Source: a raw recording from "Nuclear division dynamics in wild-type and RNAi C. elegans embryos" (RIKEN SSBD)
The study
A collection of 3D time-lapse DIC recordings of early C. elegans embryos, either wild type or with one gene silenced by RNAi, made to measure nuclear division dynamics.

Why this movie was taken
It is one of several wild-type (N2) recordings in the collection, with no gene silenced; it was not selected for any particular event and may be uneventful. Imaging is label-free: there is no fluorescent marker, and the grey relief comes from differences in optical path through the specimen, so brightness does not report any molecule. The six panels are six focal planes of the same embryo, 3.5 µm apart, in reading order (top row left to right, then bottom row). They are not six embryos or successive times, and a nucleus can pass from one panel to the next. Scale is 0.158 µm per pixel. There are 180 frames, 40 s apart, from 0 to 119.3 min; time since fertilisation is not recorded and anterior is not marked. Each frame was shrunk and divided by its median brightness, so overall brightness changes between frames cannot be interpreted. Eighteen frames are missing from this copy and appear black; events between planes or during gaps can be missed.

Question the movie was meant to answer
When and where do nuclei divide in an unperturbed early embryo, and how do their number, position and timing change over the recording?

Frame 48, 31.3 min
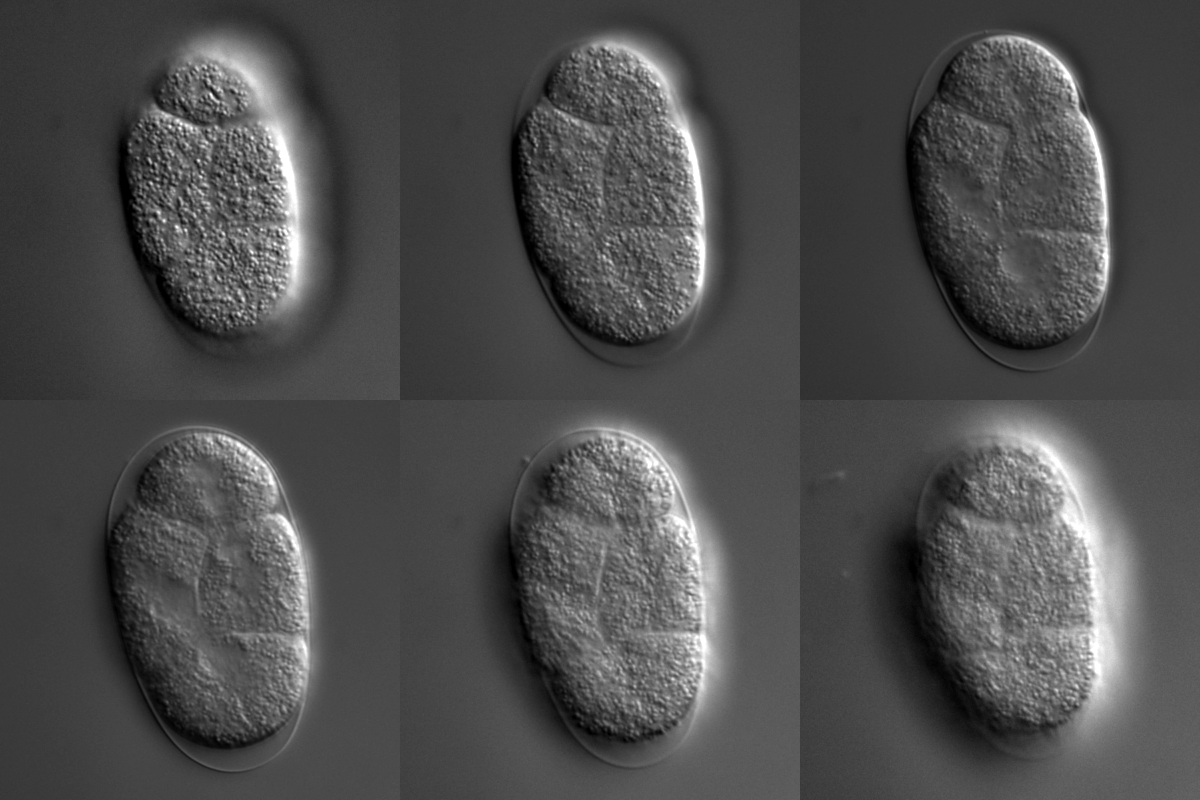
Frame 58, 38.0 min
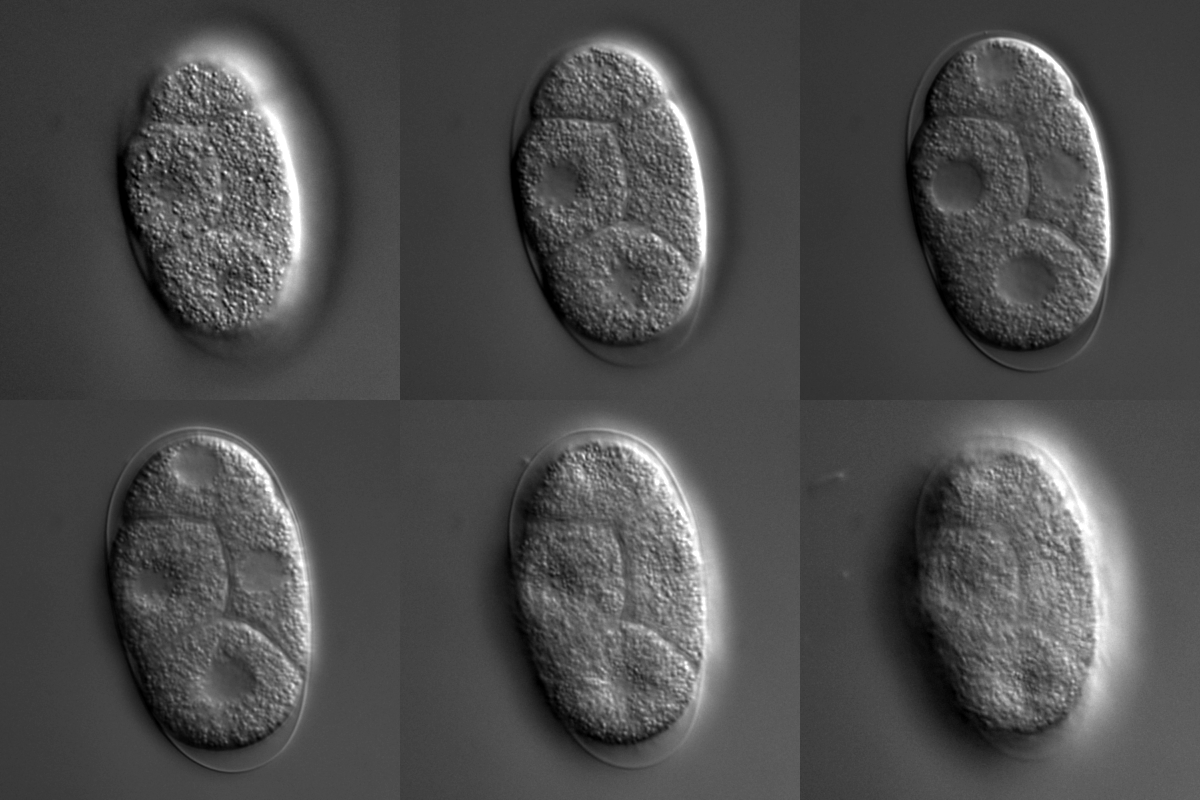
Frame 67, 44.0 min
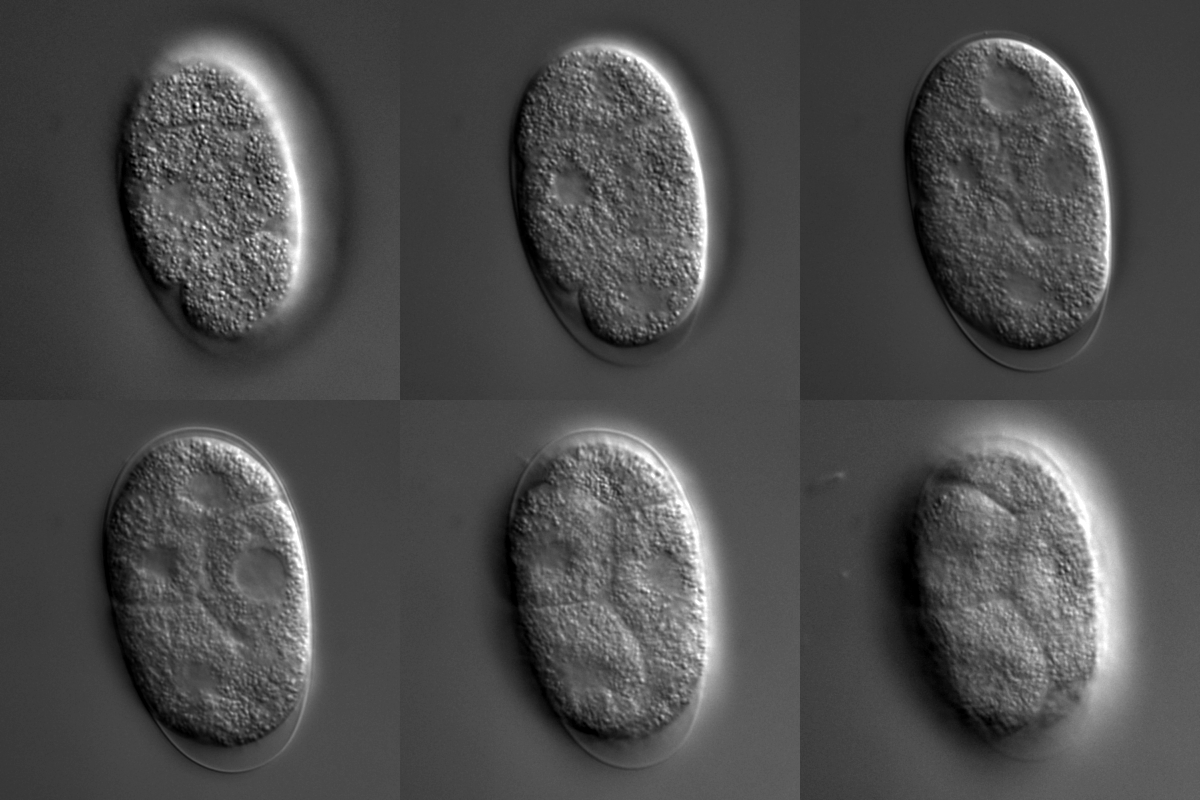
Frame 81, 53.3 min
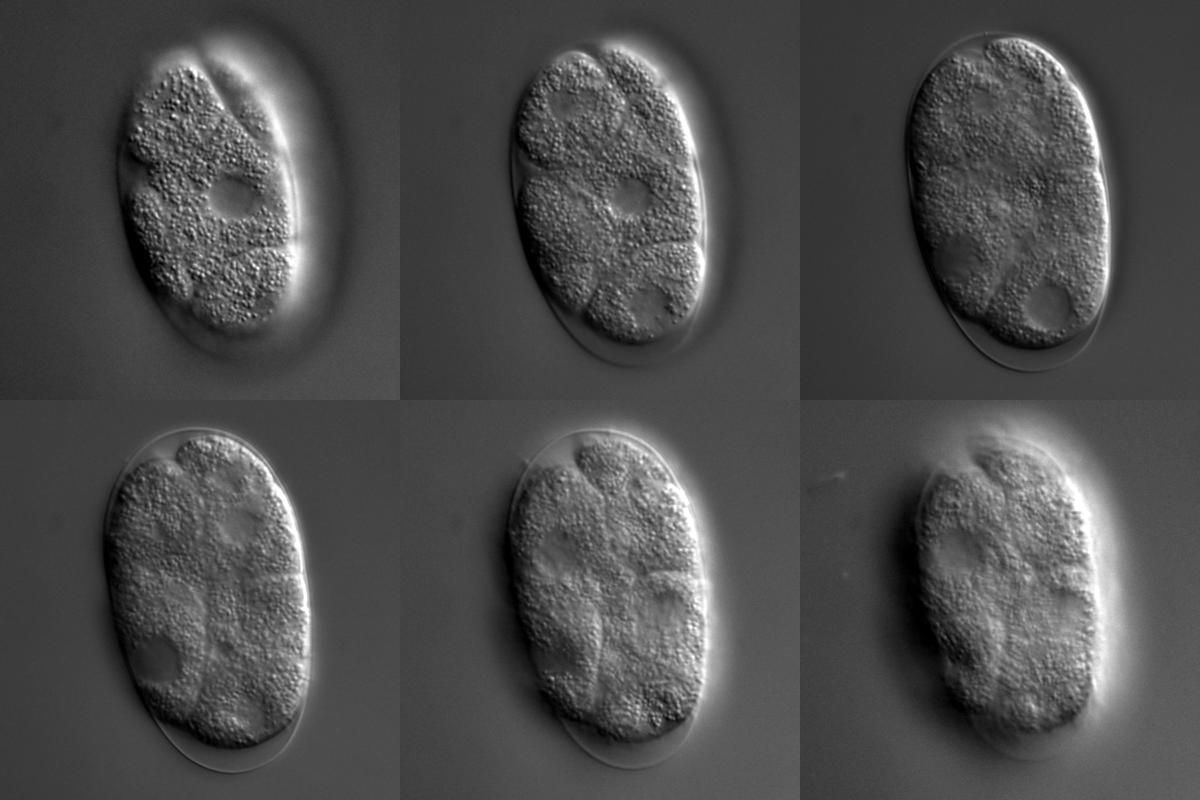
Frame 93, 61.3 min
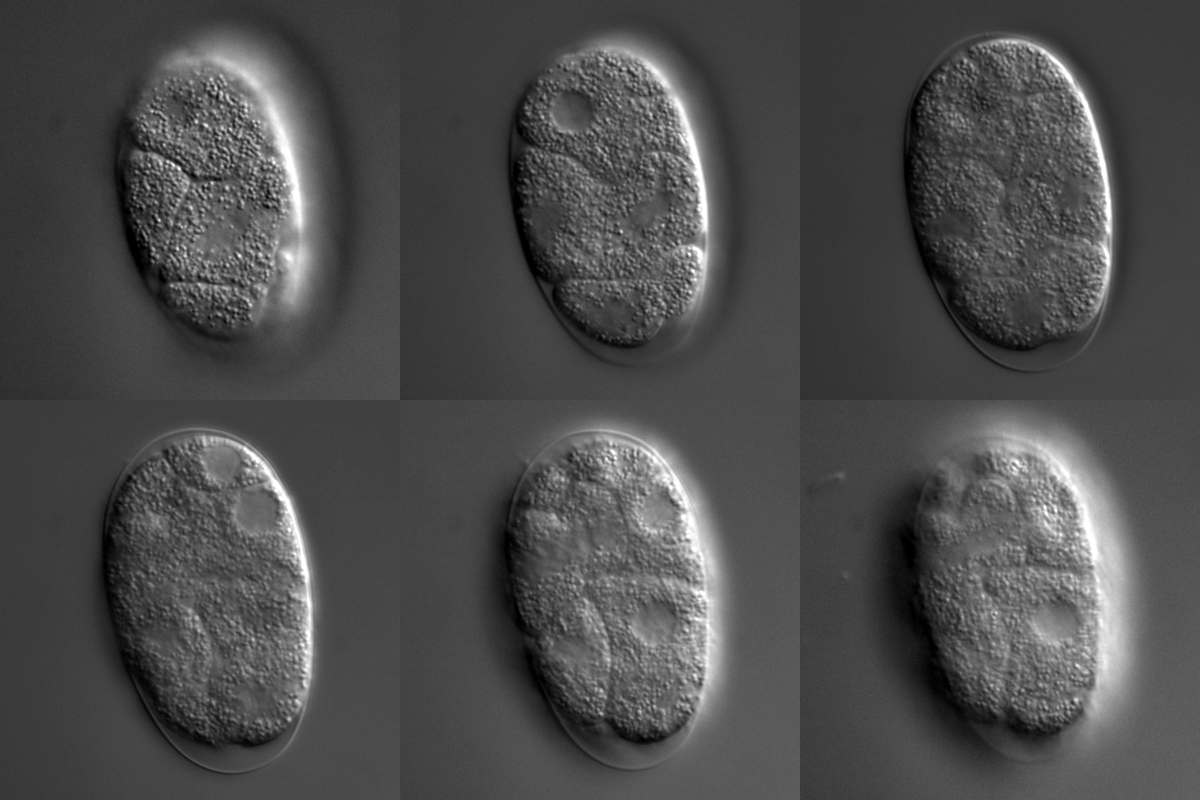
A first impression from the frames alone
The embryo surface seems to alternate between notched (AB interphase) and smooth (AB mitosis). Seen: the outline is lobed at 34-38 min, smooth at 44.0, notched at 53-57, smoother at 61-64.6, notched at 68-74, smooth at 81.3, notched in several planes at 101-108.6, and smoother again in most planes at 112-115. At 108.6 min the deepest plane has an anterior-dorsal concavity opposite the posterior-ventral step, and the concavity is reduced by 112.0. The smooth phases match the AB mitotic rounds, and cell boundaries also look fainter then. Single-cell mitotic rounding would be expected to make the surface bumpier. Inference: AB-derived cells fill most of the shell, so their synchronous stiffening may press the whole aggregate against it, and clefts reopen as they relax. Some notches (31, 53, 76 and 82 min) are partly cytokinetic furrows, and a deep ventral notch persists at 112-119.

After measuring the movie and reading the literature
Clefts flatten late in four-cell worm embryos
In four of four normal worm embryos the clefts on one measured side became shallower late in the four-cell stage, as already published, but a repeated notched-and-smooth rhythm through later division rounds was not reproduced, and the cause was not tested here.

The first reader saw the outline alternate between notched and smooth in step with AB mitoses, and proposed that synchronous stiffening presses the cells onto the shell. The claim needs three tests: a rhythm in the outline locked to AB rounds, its repetition in other embryos, and evidence of pressing. The first two came out against it or weak; the third can be checked only geometrically.

I traced both flanks in every frame of four wild-type embryos and measured cleft depth below a convex envelope. In the main movie the outline does fluctuate, with lows near frames 67, 123 and 169-175 that match AB rounds at about 65, 122 and 169. But lows at 105 and 151 fall in AB interphase, and the match is not better than shifted times (p = 0.25 and 0.49). Two of three replicates show the opposite sign. Over 19 rounds the bright flank smooths before division in 11 and notches after it in 12; neither departs from chance, and moving the by-eye times by two frames does not rescue it.

One part repeats. Late in the 4-cell stage, bright-flank clefts are shallower than early in 4 of 4 embryos, in 14 of 17 planes; the dark flank agrees in only 11 of 17. In three embryos, in 13 of 13 planes, that margin sits further from the shell curve while it flattens, by 1-13 px. There, shell contact on that flank cannot be what flattens it. In the main embryo the margin does not retreat, and one dark-flank plane moves 5 px towards the shell, so pressing is not excluded in that one.

This late 4-cell flattening matches published compaction of AB daughters and EMS, driven by rising free-surface tension and seen without an eggshell (PMC12236823). Rounding towards late metaphase in single cells is also published (PMC10070942), as is inferred AB tension that drops at anaphase (PMC11637313). DIC shows none of these forces, so the cause here is inferred from those papers. Furrows in profile add notches in two embryos after the first round; that they lie out of profile in the main movie is also inference.

Could processing have made it? Optical sections change with rotation and axial shift, averaging hides single clefts, poles were left out, and dark-flank traces sometimes jump to the shell. Closure is nonetheless visible in unprocessed-intensity strips.

The record does not mention outlines, and no source paper was found. Verdict: an observation partly present in one movie, not a reproducible rhythm; its repeatable component is already known.

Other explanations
(a) Synchronous AB stiffening presses the aggregate onto the shell (about 10%). For: smooth frames coincide with AB rounds in the main movie; there the margin does not retreat and one dark-flank plane moves 5 px towards the shell. Against: shift tests p = 0.25 and 0.49; opposite sign in 2 of 3 replicates; flattening with bright-flank retreat in 3/4 embryos; compaction reported without a shell.
(b) Cytokinetic furrows and cell rearrangement alone (about 10%). For: post-division rise in 11 of 15 events in the other movies; the f75-83 peak follows the AB and EMS/P2 divisions. Against: clefts shallow gradually with no division completing, other4 f26-40 and main f51-66. Passive relaxation of old furrows is hard to separate from active compaction in DIC.
(c) Measurement artefact as the main cause (about 5%): the two-dimensional optical section can change with rotation or axial shift, the convex envelope averages over a flank, and the trace can jump to the shell on dark flanks. Against: closure in 14/17 planes and visible in raw strips.

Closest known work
Nearest: PMC12236823 (opened, passages). External contact angles grow about 10-20° during the 4-cell stage; cell-medium tension rises through interphase (ABx about 1.5-fold, EMS over 3-fold); ABx(2)-EMS compact late in the 4-cell stage, also without eggshell, and less so under blebbistatin. Same: clefts flatten before ABx/EMS divide. Differs: angles and tensions of identified cells, mainly 2- and 4-cell stages, not whole-outline convexity over five AB rounds. A caption suggests its Fig 1 shows the angles in brightfield. Left as new: only the whole-outline measure over later rounds, which gave no consistent rhythm.
PMC10070942 (opened, passages; Onami lab): sphericity rises to late metaphase in all 76 cell types of 32 embryos; single-cell shape, not outline.
PMC11637313 (opened, passages): inferred ABa/ABp tension shows mitotic rounding and drops at anaphase; tension, not outline.
PMC3254656 (not opened; abstract): cortical tension sets the AB/P1 contact curve at the 2-cell stage.

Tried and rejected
Texture segmentations captured the shell or leaked into nuclei; texture-based tracing followed the shell. Dark-flank ridge traces are noisier. An automatic nuclear index did not mark mitoses cleanly, so AB times are by eye, about ±2 frames; shifting them by 2 frames did not create a significant effect. A first batch left no output and was rerun. The claim that clefts usually reopen at each AB division was dropped: 12/19, p = 0.36. An earlier count of later-round pre-division falls was wrong and is corrected to 7/15. Not possible here: membrane or myosin markers, shell removal. Not done: RNAi movies, three-dimensional surface reconstruction.

